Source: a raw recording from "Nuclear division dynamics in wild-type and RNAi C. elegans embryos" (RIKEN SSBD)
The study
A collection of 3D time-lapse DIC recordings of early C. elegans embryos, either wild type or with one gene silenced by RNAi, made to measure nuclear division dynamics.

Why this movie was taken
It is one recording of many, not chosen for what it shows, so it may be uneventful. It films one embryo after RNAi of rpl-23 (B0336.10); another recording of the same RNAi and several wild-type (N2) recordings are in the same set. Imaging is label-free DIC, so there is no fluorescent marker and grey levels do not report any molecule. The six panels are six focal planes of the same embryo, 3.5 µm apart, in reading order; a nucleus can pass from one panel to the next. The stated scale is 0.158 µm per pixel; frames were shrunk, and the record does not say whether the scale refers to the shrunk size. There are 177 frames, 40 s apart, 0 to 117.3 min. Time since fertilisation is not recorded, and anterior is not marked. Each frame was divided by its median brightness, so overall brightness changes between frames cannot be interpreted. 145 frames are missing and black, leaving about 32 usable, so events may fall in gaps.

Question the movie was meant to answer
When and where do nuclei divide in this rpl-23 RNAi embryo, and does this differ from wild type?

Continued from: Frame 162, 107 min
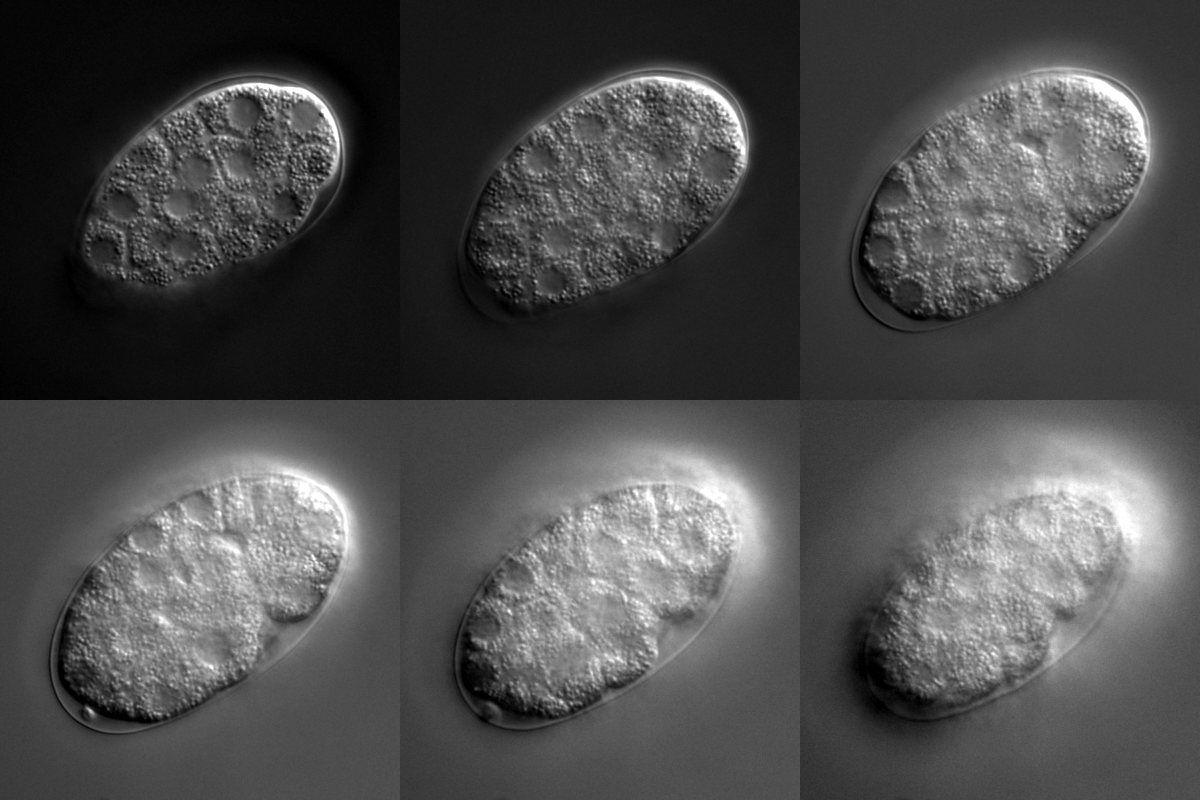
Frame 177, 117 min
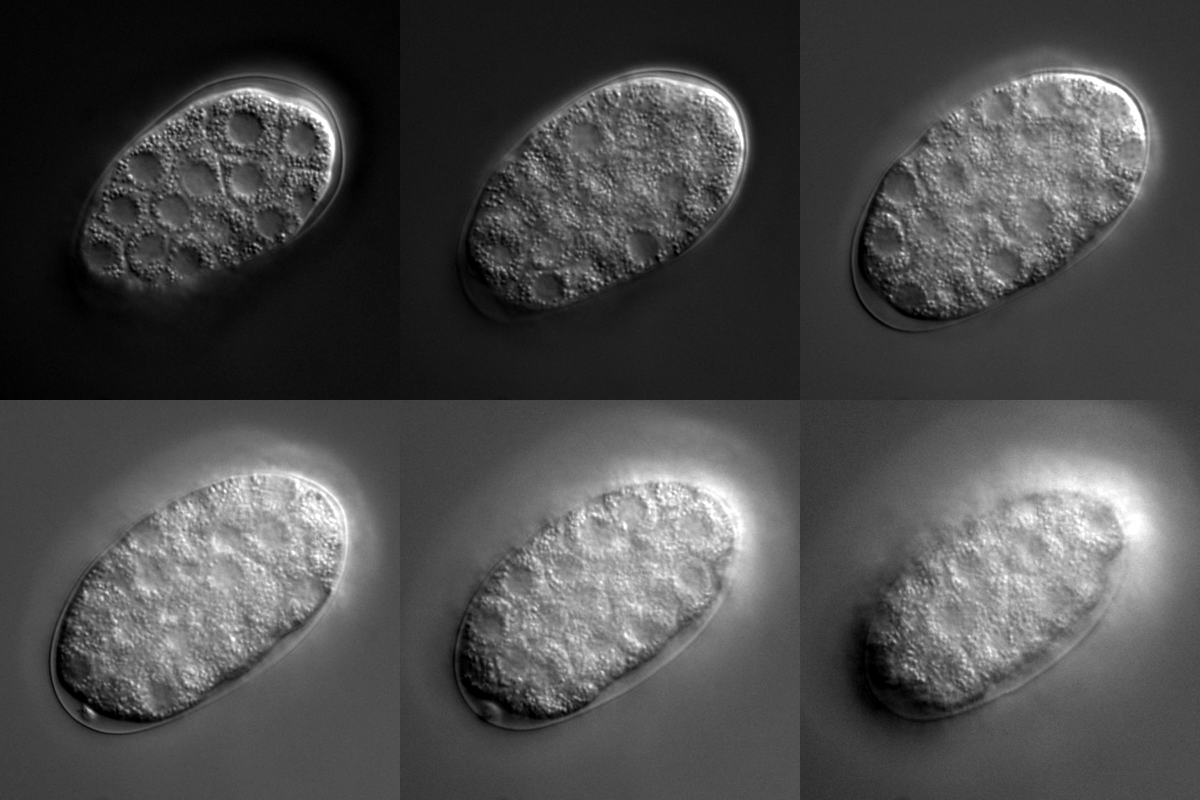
The ventral surface has closed over while the AB descendants remain in interphase. The posterior–ventral cleft is shallower by 112 min and gone from the deeper planes by 117 min, leaving a smooth, slightly flattened margin. The once-rounded posterior cells now lie flush with their neighbours, and round nuclei are visible among them. Cells flattening after division would explain this, as would neighbours spreading over ingressed cells; in wild type, gastrulation clefts also close this way. The open cleft at 107 min was therefore a passing stage, not a failure to seal.

On the shallow face about a dozen AB nuclei are larger and crisper, as expected of growth through S phase, and none shows clear breakdown. The two large interior nuclei have not returned; smaller nuclei lie at mid-depth, compatible with completed E-daughter divisions but not proof of them.

*rpl-23* RNAi has permitted probably five AB rounds with broadly normal order and asymmetry. Against the wild-type recordings this embryo runs somewhat late, but one embryo at an unrecorded temperature cannot tie that to the knockdown.

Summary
The embryo partitions its maternally loaded cytoplasm among ever smaller cells, using polarity to make unequal sisters and giving each lineage its own cycle. At 0 min the pronuclei had met; by 6 min the zygote was in cytokinesis, making a larger AB and smaller P1. AB and P1 divided unseen between 14 and 26 min, giving a wild-type-like diamond. ABa and ABp entered mitosis together at about 33–34 min; EMS followed at 35–41 min and P2 at 41–45 min, apparently leaving a small P3. AB cells re-entered mitosis by 49 min, then by 67 min, with nuclei re-formed by 70, and probably near 93 min, reaching perhaps 32 AB cells by 100 min: five AB rounds. MS, E and probably C divided in sequence between these rounds. A probable E-daughter nucleus sank from about 5 to 11 µm below the ventral surface between 70 and 100 min; it and a second large interior nucleus broke down by 107 min. A ventral cleft deepened by 107 min and closed by 117 min.

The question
This movie answers partly. It brackets when nuclei divide: the zygote at 2–6 min, AB and P1 at 14–26, AB daughters at 33–35, EMS and P2 at 35–45, AB granddaughters at 45–51, and later AB rounds at 61–70 and 93–100. It places early divisions by cell, but later ones only by region, and spindle positions are often hidden by gaps. The 6, 14, 26, 34, 41, 45, 49, 51, 70 and 84 min frames are most useful. Order, AB synchrony and P0 and P2 asymmetry look like the four wild-type recordings, so *rpl-23* RNAi causes no gross early defect here. In tempo, AB-daughter anaphase comes about 28 min after the first furrow (wild type 25–27) and the fifth AB mitosis about 87–88 min (wild type 77–86). The second *rpl-23* RNAi embryo reaches that mitosis at about 81 min, inside the wild-type range, so no consistent delay is shown. Temperature and knockdown remain unknown.

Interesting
1. This embryo falls behind wild type roughly in proportion to elapsed time, by a few to about 13 per cent depending on the wild-type embryo. AB cycles lengthen from 12–16 to 26–32 min, but wild-type ones lengthen too, from 14–15 to 22–25. A slightly cooler stage would slow every cycle alike; scarcer new protein could do so too. I am fairly sure of the lag in this embryo, and doubt it is an RNAi effect because its sibling lacks it. Histone-GFP timing in both genotypes at one temperature, with knockdown measured, would test this.

2. Around 41 min the shallower AB granddaughter nucleus in each pair lies further anterior, consistent with wild-type left–right handedness. This suggests that the actomyosin-driven chiral skew of AB divisions (PMC7394549) survives knockdown. Confidence is moderate, as focal direction is unrecorded. Full 3D spindle tracking and cortical-flow imaging with myosin-GFP would test it.

3. Two large interior nuclei outlast a whole AB division and break down together at 105–107 min, about 45–50 min after E divided. Wild-type Ea and Ep have an unusually long cycle, about 40–42 min (PMC4152275), so these are probably the internalised E daughters, and the delay that lets them ingress seems intact. A wild-type recording shows similar interior nuclei and a similar passing ventral cleft. Confidence is moderate; an *end-1* or *end-3* reporter with membrane and myosin markers would identify the cells and show apical constriction.

